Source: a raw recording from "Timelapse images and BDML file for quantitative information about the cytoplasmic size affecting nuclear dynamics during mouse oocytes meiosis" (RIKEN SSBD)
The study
The authors follow live mouse oocytes with normal, experimentally halved or doubled cytoplasm through meiosis I by 3D confocal time-lapse, to test how cytoplasm size affects the acentrosomal spindle and chromosome alignment.

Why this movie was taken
It is one of several kinetochore recordings, apparently for kinetochore tracking (file name), made with different cytoplasm volumes. This oocyte's cytoplasm was halved. Magenta: chromosomes (H2B-mCherry). Green: kinetochores (2mNeonGreen-CENP-C). The spindle is unlabelled and may be seen side-on, tilted or end-on. The field is 27 µm (0.104 µm per pixel), smaller than the cell. 121 frames, 3 min apart, 0 to 360 min from the first frame; nuclear envelope breakdown time is not recorded and only part of meiosis I may be covered. Each frame is a maximum projection of 17 planes 1.5 µm apart, lightly smoothed, so depth is lost. Files numbered backwards (inferred) were reversed to play forward. Black edge strips appear to be drift-correction padding.

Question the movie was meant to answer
How do chromosomes and kinetochores move and arrange themselves over time in an oocyte with halved cytoplasm?

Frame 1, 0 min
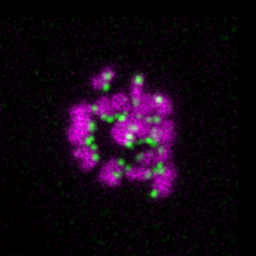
The oocyte is in what looks like early prometaphase I, its chromosomes condensed and gathered around a central space but not yet lined up. A mouse oocyte carries 20 bivalents, each a pair of homologues held together by crossovers and arm cohesion. CENP-C marks the kinetochores; sister kinetochores normally act as one unit, so each bivalent offers two, about 40 in all, though overlap in the projection prevents a full count here.

Without centrosomes, microtubules grow around chromosomes and from many organising centres, and motors sort them into a bipolar spindle. In other mouse oocytes, chromosomes first form a ring, the prometaphase belt, around the young spindle, before the homologues' kinetochores attach to opposite poles and congress to the equator. Halving the cytoplasm tests whether less volume, and so probably a smaller spindle, changes how well they align.

Here, H2B-marked chromosomes form an irregular ring roughly 11–13 µm across, many with kinetochores on the inner edge and arms outward. That is what I would expect if kinetochores engage a central microtubule mass, which is unlabelled. One chromosome lies detached outside the ring and another projects from it, its kinetochore at the tip, so organisation is incomplete. An end-on view could exaggerate the ring.

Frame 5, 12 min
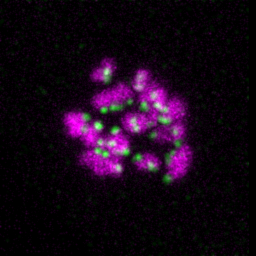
The oocyte's bivalents are being rearranged individually rather than gathering at an equator, as expected while kinetochore attachments are still forming and changing. The ring is losing its open, hollow form. A bivalent in the central space and the chromosomes along one side of the ring have drawn together by about 3 µm, and they now overlap in projection, while gaps have opened elsewhere in the rim. Most of this happened after 6 min. The chromosome group has also broadened from about 11 to 13.5 µm, which could reflect a growing microtubule mass or simply a change in tilt.

Several chromosomes on the rim still have CENP-C kinetochores lined up on their inner side, which supports engagement with central microtubules. The detached chromosome keeps its distance, though one kinetochore stays toward the group; it is probably not yet stably bioriented. The projecting chromosome's two apparent kinetochores now lie about 1 µm apart instead of 2 µm, suggesting reduced tension or rotation in depth.

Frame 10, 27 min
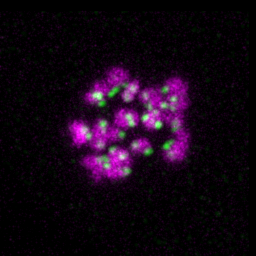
The oocyte is gathering its outlying bivalents into the belt, but it is still in prometaphase with no equatorial plate. The formerly detached chromosome joins the rim beside its neighbours, closing from about 6 to 4 µm from the central bivalent, mostly by 21 min, then holding. One of its CENP-C kinetochores now faces inward, which suggests that it has engaged the microtubule mass, though motors on its arms could also have carried it.

The projecting bivalent leaves one rim cluster for the neighbouring one by about 18 min. Its kinetochore pair changes orientation while staying roughly 1 µm apart, so rotation without sustained stretch is more likely than stable biorientation. Elsewhere, kinetochores cluster on inner edges, and one bright rim chromosome separates from its neighbours with both visible kinetochores inward.

The group contracts only slightly, to roughly 12–13 µm, so its earlier broadening was not the start of steady growth. Tilt remains a possible contributor.

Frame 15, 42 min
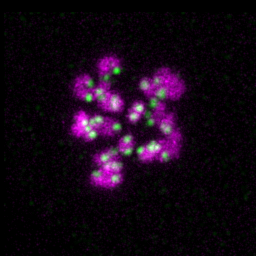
The oocyte is still in prometaphase, and its bivalents keep exchanging places within the belt rather than congressing to a plate. A small bivalent from the rim approaches the central one by 33 min and slides past it. By 42 min it lies about 2 µm further inward, while the formerly central bivalent has joined the rim. Another inner bivalent travels about 3–4 µm around the inside of the belt to a different rim group. Such independent movements suggest kinetochores gliding along microtubules or changing attachments, not yet held in balanced tension.

At one side, two rim bivalents draw apart, mostly after 36 min, each keeping its CENP-C kinetochores inward and arms outward. This supports continued engagement with central microtubules, perhaps with arms pushed outward. One peripheral kinetochore pair stays 2–2.5 µm apart from 36 min, possibly a stretched bivalent, though pairing is uncertain.

The group lengthens along one axis from about 12 to 14 µm, mostly by 39 min; spindle growth or tilt could explain this.

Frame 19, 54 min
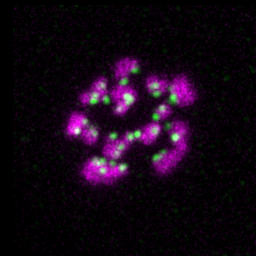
The oocyte's bivalents clear the upper part of the belt's interior, which they had partly filled since 12 min, but the ring is not fully hollow. The small inner bivalent closes about 2.5 µm on an upper rim group, mostly by 45 min, overlaps it by 48 min and stays there. Another bivalent leaves one side group and joins the chromosomes below it, helping to form a chain of bivalents that still crosses the lower interior at 54 min. The reopened space is probably occupied by unlabelled microtubules, along whose surface the chromosomes slide, although rotation toward an end-on view could also expose it.

In the lowest cluster, CENP-C kinetochores that were scattered become concentrated along the inner side by 51 min, with arms outward, so more of them may be engaging the spindle. By 54 min, neighbouring bivalents have separated around the opposite side, as if moved independently, and the group has begun a slight clockwise turn of about 6°. One rim bivalent keeps its kinetochore axis and about 1.3–1.7 µm spacing, hinting at a steadier attachment.

The group is now rounder, about 13–14 µm across, so its earlier elongation was not sustained. No metaphase plate is evident.

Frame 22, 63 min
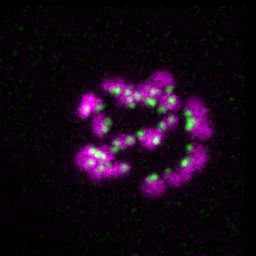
The oocyte remains in prometaphase, and its belt mostly turns as a unit rather than aligning. From 54 to 63 min, chromosomes all around the rim shift clockwise, adding up to a turn of about 20–25°, nearly half of it in the last 3 min, while the group stays roughly 13–14.5 µm across. Such shared movement suggests that a common microtubule mass turned and carried the bivalents, or that the whole oocyte rolled; with the spindle unlabelled, these cannot be separated.

Some motion is independent. The top bivalent joins its neighbours in a continuous upper arc, and one lower bivalent separates from its arc. CENP-C kinetochores on the right-hand rim keep facing inward with arms outward, as expected if they stay engaged. A central bivalent showing one kinetochore spot at 57–60 min shows two about 1.8 µm apart by 63 min, so it rotated out of depth or came under tension. The chain of bivalents across the interior persists, so the belt is not hollow.

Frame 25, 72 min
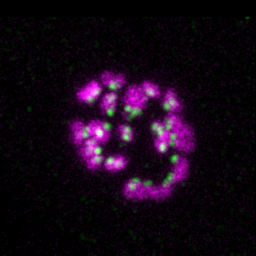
The oocyte is still in prometaphase, and its belt becomes more truly hollow as the chain of bivalents across the interior breaks up. By 66 min the central bivalent has left the chain, together with a smaller neighbour. It closes from about 5 to 2 µm on the right-hand rim and overlaps it by 72 min, probably carried along microtubules to the edge of the spindle mass.

One small bivalent is left inside. Its CENP-C pair swings through a large angle but stays only 0.7–0.9 µm apart, which suggests little tension, though an axis tilted in depth would also look short.

The upper arc splits into separate bivalents, while a left-hand rim bivalent merges with the group below it. The lower-right arc becomes continuous by 66 min and keeps its kinetochores inward and arms outward, supporting sustained engagement with central microtubules. The belt also turns clockwise by roughly 10–20° at a nearly constant 13–14 µm width, so this is rearrangement without clear expansion or a metaphase plate.

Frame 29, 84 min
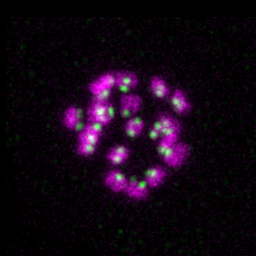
The oocyte remains in prometaphase, and its belt keeps turning clockwise while individual bivalents move within it. Chromosomes on all sides shift about 1.4–2 µm in the same sense, a further 12–18° turn at a steady 13.5–14 µm width. This again suggests that a shared microtubule mass carries the bivalents, though whole-oocyte rolling remains possible.

The clearing seen at 72 min does not last. A diffuse upper bivalent separates from its rim neighbour by 75 min and lies further inside, while the lower arc slides beneath another bivalent, leaving it inside the rim. The small inner bivalent's apparent CENP-C spacing widens from about 0.8 to 1.4 µm; this may mean growing tension or an axis turning out of depth, and overlap at 81 min makes its pairing tentative.

A left-hand bivalent separates outward by 81 min, both kinetochores still facing inward. The lower arc also loosens into distinct bivalents. Probably kinetochores still engage the spindle while arms are pushed outward, but no metaphase plate is evident.

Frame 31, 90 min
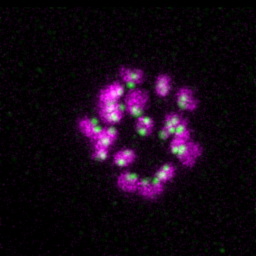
The oocyte stays in prometaphase, but the clockwise turning of its belt stops. By 87 min chromosomes around most of the rim have shifted slightly the other way, by roughly 5°, with no consistent turn after that. Earlier turning therefore looks like intermittent reorientation of the microtubule mass or oocyte, not a steady drive.

Local rearrangement dominates the left side. The separated left-hand bivalent rejoins the lower chromosomes by 87 min, both CENP-C kinetochores still facing inward, while the left chain breaks above them and its upper bivalents pack together. The returning bivalent's kinetochore spacing falls from about 1.3 to 0.9 µm, so it was probably not stably stretched, though tilt could contribute.

The small inner bivalent keeps a spacing of about 1.2–1.4 µm, so its widening since 72 min persists, which hints at some sustained tension. Along the bottom arc, kinetochores continue to line the inner edge. The belt remains about 13–14 µm across, with no metaphase plate.

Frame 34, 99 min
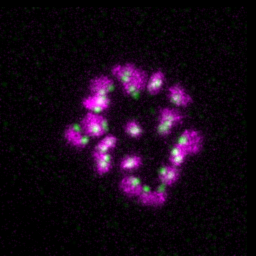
The oocyte's bivalents spread into a wider, more open prometaphase belt, probably pushed or carried to the surface of a microtubule mass, though still with no metaphase plate. The diffuse upper bivalent moves outward to overlap the top rim chromosomes by 96 min, so the gap between its lower kinetochores and the small inner bivalent more than doubles, from about 1.5 to 3.7 µm. The packed upper-left group loosens into separate bivalents, and the right-hand pair draws apart by 99 min. The belt broadens from about 13–14 to 14.5–15 µm, from spindle growth or a change in tilt. It also turns back counterclockwise by roughly 10°, which again points to intermittent reorientation rather than a steady drive.

The small inner bivalent's CENP-C spacing falls from about 1.2 to 0.7 µm by 93 min, and its spots merge by 99 min, so my earlier hint of sustained tension is not supported. A neighbouring inner bivalent's spots merge too; both axes may have turned into depth.

The left-hand bivalent again separates outward by 96 min, its kinetochore spacing rising steadily from about 0.9 to 1.6 µm. That could be renewed stretch or rotation into view.

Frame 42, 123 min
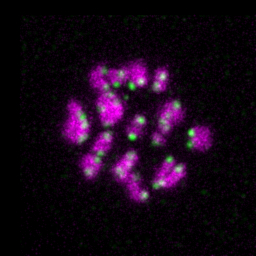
The oocyte's bivalents may be starting to share a spindle axis, although they still occupy an open belt with no metaphase plate. The small inner bivalent's merged CENP-C spots separate again, to about 1.4 µm by 111 min and 2 µm by 123 min. An upper-right bivalent and one on the inner left also show two spots by 111 min, and by 123 min all three pairs lie roughly parallel. Homologous kinetochores being pulled toward opposite poles would explain this, as would the spindle tilting from a more end-on view. Tilt alone would explain the parallel axes but need not mean more tension.

The belt keeps spreading to about 16.5 µm across by 111 min, its widest so far, then settles near 15.5 µm and turns clockwise by roughly 13° after 117 min. Attachment remains uneven. By 117 min the right-hand bivalent has detached from its chain and moved outward, both kinetochores facing inward. The outlying left-hand bivalent merges with its neighbour by 105 min, and their kinetochores later line the inner edge, consistent with engagement of the central microtubules. The upper-left cluster instead shifts inward, so the belt is less hollow.

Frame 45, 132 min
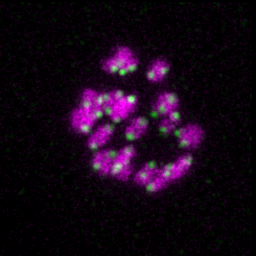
The oocyte's bivalents increasingly share an axis, as expected if a bipolar spindle is beginning to stretch homologues between its poles, but no metaphase plate is visible. The small inner bivalent keeps its CENP-C kinetochores about 2–2.3 µm apart throughout, so its widening now looks sustained. The elongated left-hand bivalent runs parallel to it, its spacing rising from about 1.9 to 2.5 µm between 129 and 132 min, and a faint right-hand pair keeps about 2 µm on the same slant. Tilt could still expose these axes together. The upper-right bivalent turns away from this direction, so not all attachments have settled.

Neighbours keep changing. One upper bivalent leaves the top chain by 126 min and joins the enlarged left cluster by 129 min, isolating the remaining top chromosomes, whose kinetochores still face inward. The detached right-hand bivalent moves back to the belt, kinetochores leading, suggesting recapture by spindle microtubules. Another lower bivalent joins the lower-right arc.

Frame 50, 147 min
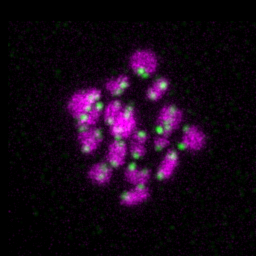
The oocyte's bivalents are becoming individually resolved and more consistently stretched, so biorientation is probably spreading, though without a metaphase plate. The lower chains break up between 138 and 144 min, and an elongated bivalent freed from the lower-right arc shows CENP-C kinetochores at opposite ends, about 2.5 µm apart. The small inner bivalent holds 2.1–2.3 µm, and a lower-left one moving inward shows about 2.2 µm.

These three axes turn counterclockwise by about 15–30° while chromosomes around much of the rim shift clockwise. Simple roll of the oocyte in the image plane cannot explain both; bivalents realigning along a changing spindle axis could, as could a change in tilt. The upper-right bivalent returns to a similar slant, so its earlier deviation was temporary.

Attachment still differs among bivalents. The top chromosomes and the right-hand bivalent keep their visible kinetochores on the inner edge with chromatin outward. A dense upper-left group separates from its neighbours and moves about 2 µm inward, mostly after 141 min, making the belt less hollow.

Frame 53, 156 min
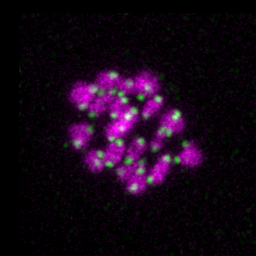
The oocyte's bivalents draw together along the axis that many of their kinetochore pairs share, as expected if biorientation is spreading and congression is beginning. Along this axis the group shortens from about 15 to 12 µm, mostly after 150 min, while across it the group still spans about 15 µm. This makes a broad band lying across the presumed spindle axis, though it is far too thick to be a metaphase plate. The top chromosome closes on its neighbours by 153 min. The lowest moves in by 156 min, after turning its CENP-C kinetochores inward, which suggests it was pulled along spindle microtubules. Its kinetochores may then separate along the shared slant, though overlap makes the pairing tentative.

The upper-right bivalent stretches from about 1.5 to over 2 µm, while the small inner, lower-left and lower-right ones hold roughly 2.3–2.9 µm. These axes turn clockwise and become more parallel, so tension now looks steadier, although tilt could contribute to both the shortening and the alignment.

Alignment remains incomplete: the right-hand bivalent stays peripheral with both kinetochores inward, and a left-hand one separates from the upper group.

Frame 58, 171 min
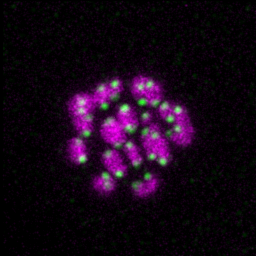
The oocyte's bivalents turn together along a reorienting spindle axis while many stay stretched, which strengthens the case that they are bioriented. The small inner, lower-left and lower-right bivalents each swing counterclockwise by about 55°, fastest before 162 min, yet their CENP-C kinetochores remain roughly 2–3 µm apart. Chromosomes around the rim shift the same way, but mostly by only 10–30°. Rigid in-plane rotation cannot explain that difference; microtubules realigning around a new pole axis could, as could a changing tilt.

More pairs share the axis. The dense inner chromatin resolves by 168 min into two side-by-side bivalents, each apparently stretched over 2 µm, and the left-hand bivalent swings parallel to them.

The right-hand bivalent rejoins the belt by 171 min, kinetochores leading, probably drawn in by the spindle. The lowest one still has both kinetochores inward, so its possible stretch at 156 min is not supported. Congression does not hold. The group stays compact along the shared axis, about 11.5 µm, at 159–165 min, then widens again to about 13 µm and becomes round by 171 min, so bivalents either slip back from the equator or are seen from a new tilt.

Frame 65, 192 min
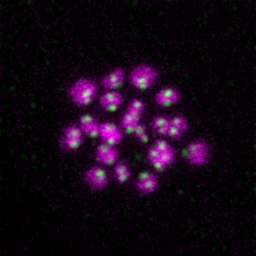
The oocyte's bivalents are probably still bioriented, but the spindle axis seems to be turning toward the viewer, so we see the chromosome group more nearly end-on. The small inner bivalent's CENP-C spacing falls from about 2 to 1 µm, the lower-left one's from 2.4 to 1.4 µm, and the lower-right pair shortens too, all mainly after 186 min, while their chromatin rounds up. Such shared foreshortening fits tilt better than simultaneous loss of tension, though the projection cannot exclude relaxation. Their shared axis first swings counterclockwise by about 25–30°, then back, becoming steep by 189 min.

Bivalents also separate from one another: the top group splits by 180 min, the two dense inner ones by 177 min, and the small inner bivalent moves to the bottom rim. Attachment remains uneven. The right-hand bivalent leaves the belt again after 186 min, kinetochores inward, and several rim bivalents keep theirs on the inner side. The group fills a disc about 16 by 13.5 µm, but a plate cannot be confirmed from this view.

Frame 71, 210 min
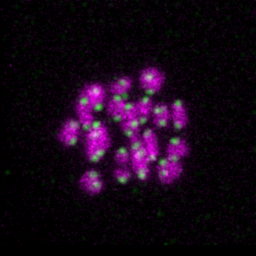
The oocyte's bivalents are again seen stretched along a shared spindle axis, which favours tilt over lost tension as the cause of the shortening at 192 min. CENP-C spacing in the upper-right bivalent rises from about 1 to 2.3 µm, mostly after 204 min, and an inner-left one lengthens from about 1.7 to 2.7 µm. Most pairs now run nearly parallel, as expected if many homologues are bioriented.

The small bivalent, now on the lower rim, widens gradually from about 1 to 1.8 µm by 207 min, then jumps to 3 µm with a gap in its chromatin. Its homologues may be joined by a strand too thin to see, or may have separated early; one frame cannot distinguish these.

Two dense inner-left bivalents, lying end to end at 198 min, slide into overlap, suggesting local congression. The right-hand bivalent rejoins the belt by 207 min, kinetochores leading. The group still spans about 13.5 µm along the shared axis, so no plate has formed.

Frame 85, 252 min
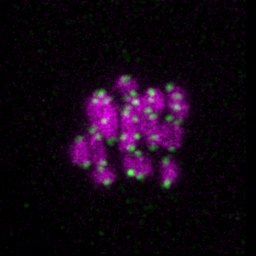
The oocyte's bivalents draw closer together while remaining stretched along a common axis, which suggests that congression has resumed, although they still do not form a metaphase plate. At 213–228 min many stand end to end in parallel columns along the presumed spindle axis, oriented alike but not level with one another, and one stretches outward at the top by 222 min. The group then shortens along this axis from about 13.5 to 11–11.5 µm, mostly after 237 min. Left-hand bivalents stacked end to end at 231 min lie largely side by side by 246 min, and upper rim bivalents move in against the central ones. The belt's open interior largely fills, as expected if balanced pulling draws bioriented homologues toward the equator, though tilt could add to the overlap.

Biorientation does not ensure alignment: lower and left-hand bivalents remain off-centre with CENP-C kinetochores about 2.3–2.7 µm apart. The slender right-hand bivalent slides about 3 µm down the rim by 231 min, keeping a similar stretch.

The gap in the small bivalent at 210 min was probably not early separation: what appears to be the same bivalent has continuous chromatin between its kinetochores at 231 min, although crowding makes its identity tentative.

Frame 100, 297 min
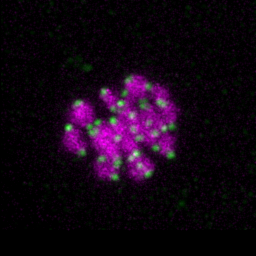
The oocyte's bivalents come closest yet to a metaphase arrangement, then loosen and regather twice, so congression is probably advancing without yet being stable. By 258 min and still at 267 min, the central bivalents sit side by side in a band, with many CENP-C kinetochores lining its two long edges, roughly 4 µm apart; the whole group measures about 13 by 10 µm. This is expected if microtubules pull homologues toward opposite poles. Several bivalents remain off the band, mostly below it, so it is only a partial plate.

At 270–273 min the lowest bivalents trail outward and an upper-left one separates from the band, lengthening the group along its kinetochore axis to about 12.5 µm. It shortens to about 11 µm by 279 min, lengthens again to about 12.5 µm at 285–291 min, when a diagonal cleft opens through it, then regathers to 10–11 µm by 297 min. Such back-and-forth could be bivalents slipping from and returning to the equator, or changes in tilt.

Many kinetochore axes come to slant counterclockwise, most strongly in the lower-right bivalent, while the left-hand one stays stretched near 3 µm. The spindle probably turned. No anaphase separation is evident.

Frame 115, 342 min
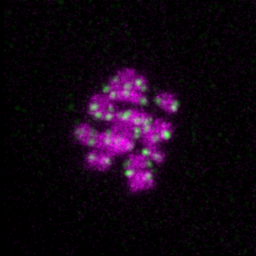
The oocyte now forms its clearest metaphase-like plate, with most bivalents probably bioriented and near the equator, although a few remain off it. The group first loosens at 306 min with kinetochore pairs still stretched about 2–2.5 µm, so that spread is unlikely to be tilt alone. Bivalents then pack together at 312–318 min. By 327 min they form a diagonal band about 12 µm long, with CENP-C kinetochores lining both long edges 5–6 µm apart, as expected if homologues are pulled toward opposite poles. Outliers persist at both ends and on the right flank.

By 336 min the group broadens and gaps open between bivalents. By 342 min, several clear pairs are only about 1.6–2 µm apart. This shared shortening suggests that the plate turned partly face-on, though bivalents slipping off the equator under lower tension could contribute. The shared axis has also swung counterclockwise toward horizontal, so the spindle or oocyte is still turning. Homologues show no coordinated anaphase separation.

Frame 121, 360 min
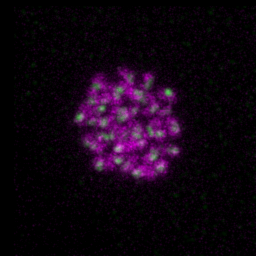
The oocyte probably enters anaphase I in the last 3 min, its homologues separating as the cohesin holding the arms together is cleaved. Through 357 min the bivalents remain recognisable, stacked side by side with CENP-C pairs still roughly parallel. Their apparent spacing is mostly about 1–2 µm, the lower-left pair falling from about 1.6 to 1.2 µm, which favours a tilted plate over progressive loss of alignment.

By 360 min those pairs are no longer recognisable. The thick bivalents have given way to many smaller, dimmer chromatin pieces, roughly 35 instead of about 20–24, most bearing a kinetochore spot, over a rounder disc about 11–12 µm across. The chromatin covers about the same area as before, so homologues have probably just come apart and not travelled far, or are moving partly along the line of sight. A sudden turn to end-on explains this less well: the bivalents seen nearly end-on at 192 min stayed thick and numbered only about 20. Three other oocytes in this dataset, one with normal and two with halved cytoplasm, also end with an abrupt break-up of their bivalents in the last 3 min, which supports anaphase onset.

No two separated masses are visible and the recording ends here, so neither complete segregation nor its accuracy can be judged.

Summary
In mouse oocytes, microtubules grow without centrosomes and are sorted into a spindle that must attach homologous kinetochores to opposite poles, then bring the bivalents to the equator. Here the spindle is unlabelled, so its behaviour is inferred. At 0 min the bivalents formed an irregular prometaphase ring, many with CENP-C kinetochores inward and arms outward. Until about 100 min they exchanged places individually while the belt turned intermittently; it was widest, about 16.5 µm, at 111 min. From 111–147 min kinetochore pairs separated to about 2–2.5 µm and became increasingly parallel, suggesting spreading biorientation. The group shortened along that axis to about 11.5 µm at 156–165 min, then widened again. Shared shortening of the pairs at 192 min and recovery by 210 min favour tilt over lost tension. Bivalents stood in end-to-end columns at 213–228 min, drew together after 237 min, formed a partial plate at 258–267 min, loosened repeatedly, and made the clearest plate, about 12 by 7 µm, at 327 min, still with outliers. Between 357 and 360 min, thick bivalents gave way to many smaller pieces, probably anaphase I onset.

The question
The movie answers partly. In this oocyte, chromosomes go from an inward-facing kinetochore ring (0, 63 min), through separate, increasingly stretched bivalents in an open belt (123–147 min), to a plate that forms and loosens (258–267, 327 min). A small inner bivalent is among the first to stay stretched, in keeping with other mouse oocytes, where chromosomes that move to the inner equator stretch earlier (PMC12457643). Alignment is gradual and repeatedly incomplete, and individual bivalents make large independent movements. The frame at 192 min shows well-resolved bivalents but is probably tilted, so their spacing is underestimated. The 360 min frame suggests homologue separation without showing two masses. Projection prevents reliable kinetochore pairing and complete counting. One normal-cytoplasm recording also passes from a ring to a plate and ends with a similar break-up of bivalents; its chromosomes spread more widely, but a single control, with stray chromosomes included, cannot assign an effect to halving the cytoplasm.

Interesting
1. A right-hand bivalent repeatedly leaves the belt (117, 189 min) and returns kinetochores leading (132, 171, 207 min). Arm ejection may compete with kinetochore pulling on an incorrectly attached bivalent. Its movements are fairly clear, though identity across gaps is tentative. Track it in 3D with labelled microtubules and inhibit chromokinesins such as Kid.

2. Apparent stretch precedes alignment by over 100 min, and compaction is lost after 165 min and again at 270–273, 285–291 and 303–309 min. Biorientation may not suffice for stable centring, perhaps because the poles are unstable. Confidence is moderate, since tilt affects both readings. Measure 3D kinetochore distances and plate width with labelled poles across cytoplasm sizes.

3. The bivalents break up within 3 min of 357 min, soon after outliers were visible at 342 min. Anaphase may begin despite imperfect alignment, as other work indicates that a few misaligned bivalents do not block meiosis I (PMC3898714). Confidence that this is anaphase is moderate to good, because the number of pieces rises and three other oocytes end in a similar way; confidence that bivalents were still misaligned is lower, because the plate was tilted. Image in 3D beyond 360 min with securin and Mad2 reporters, then count chromosomes in the egg.

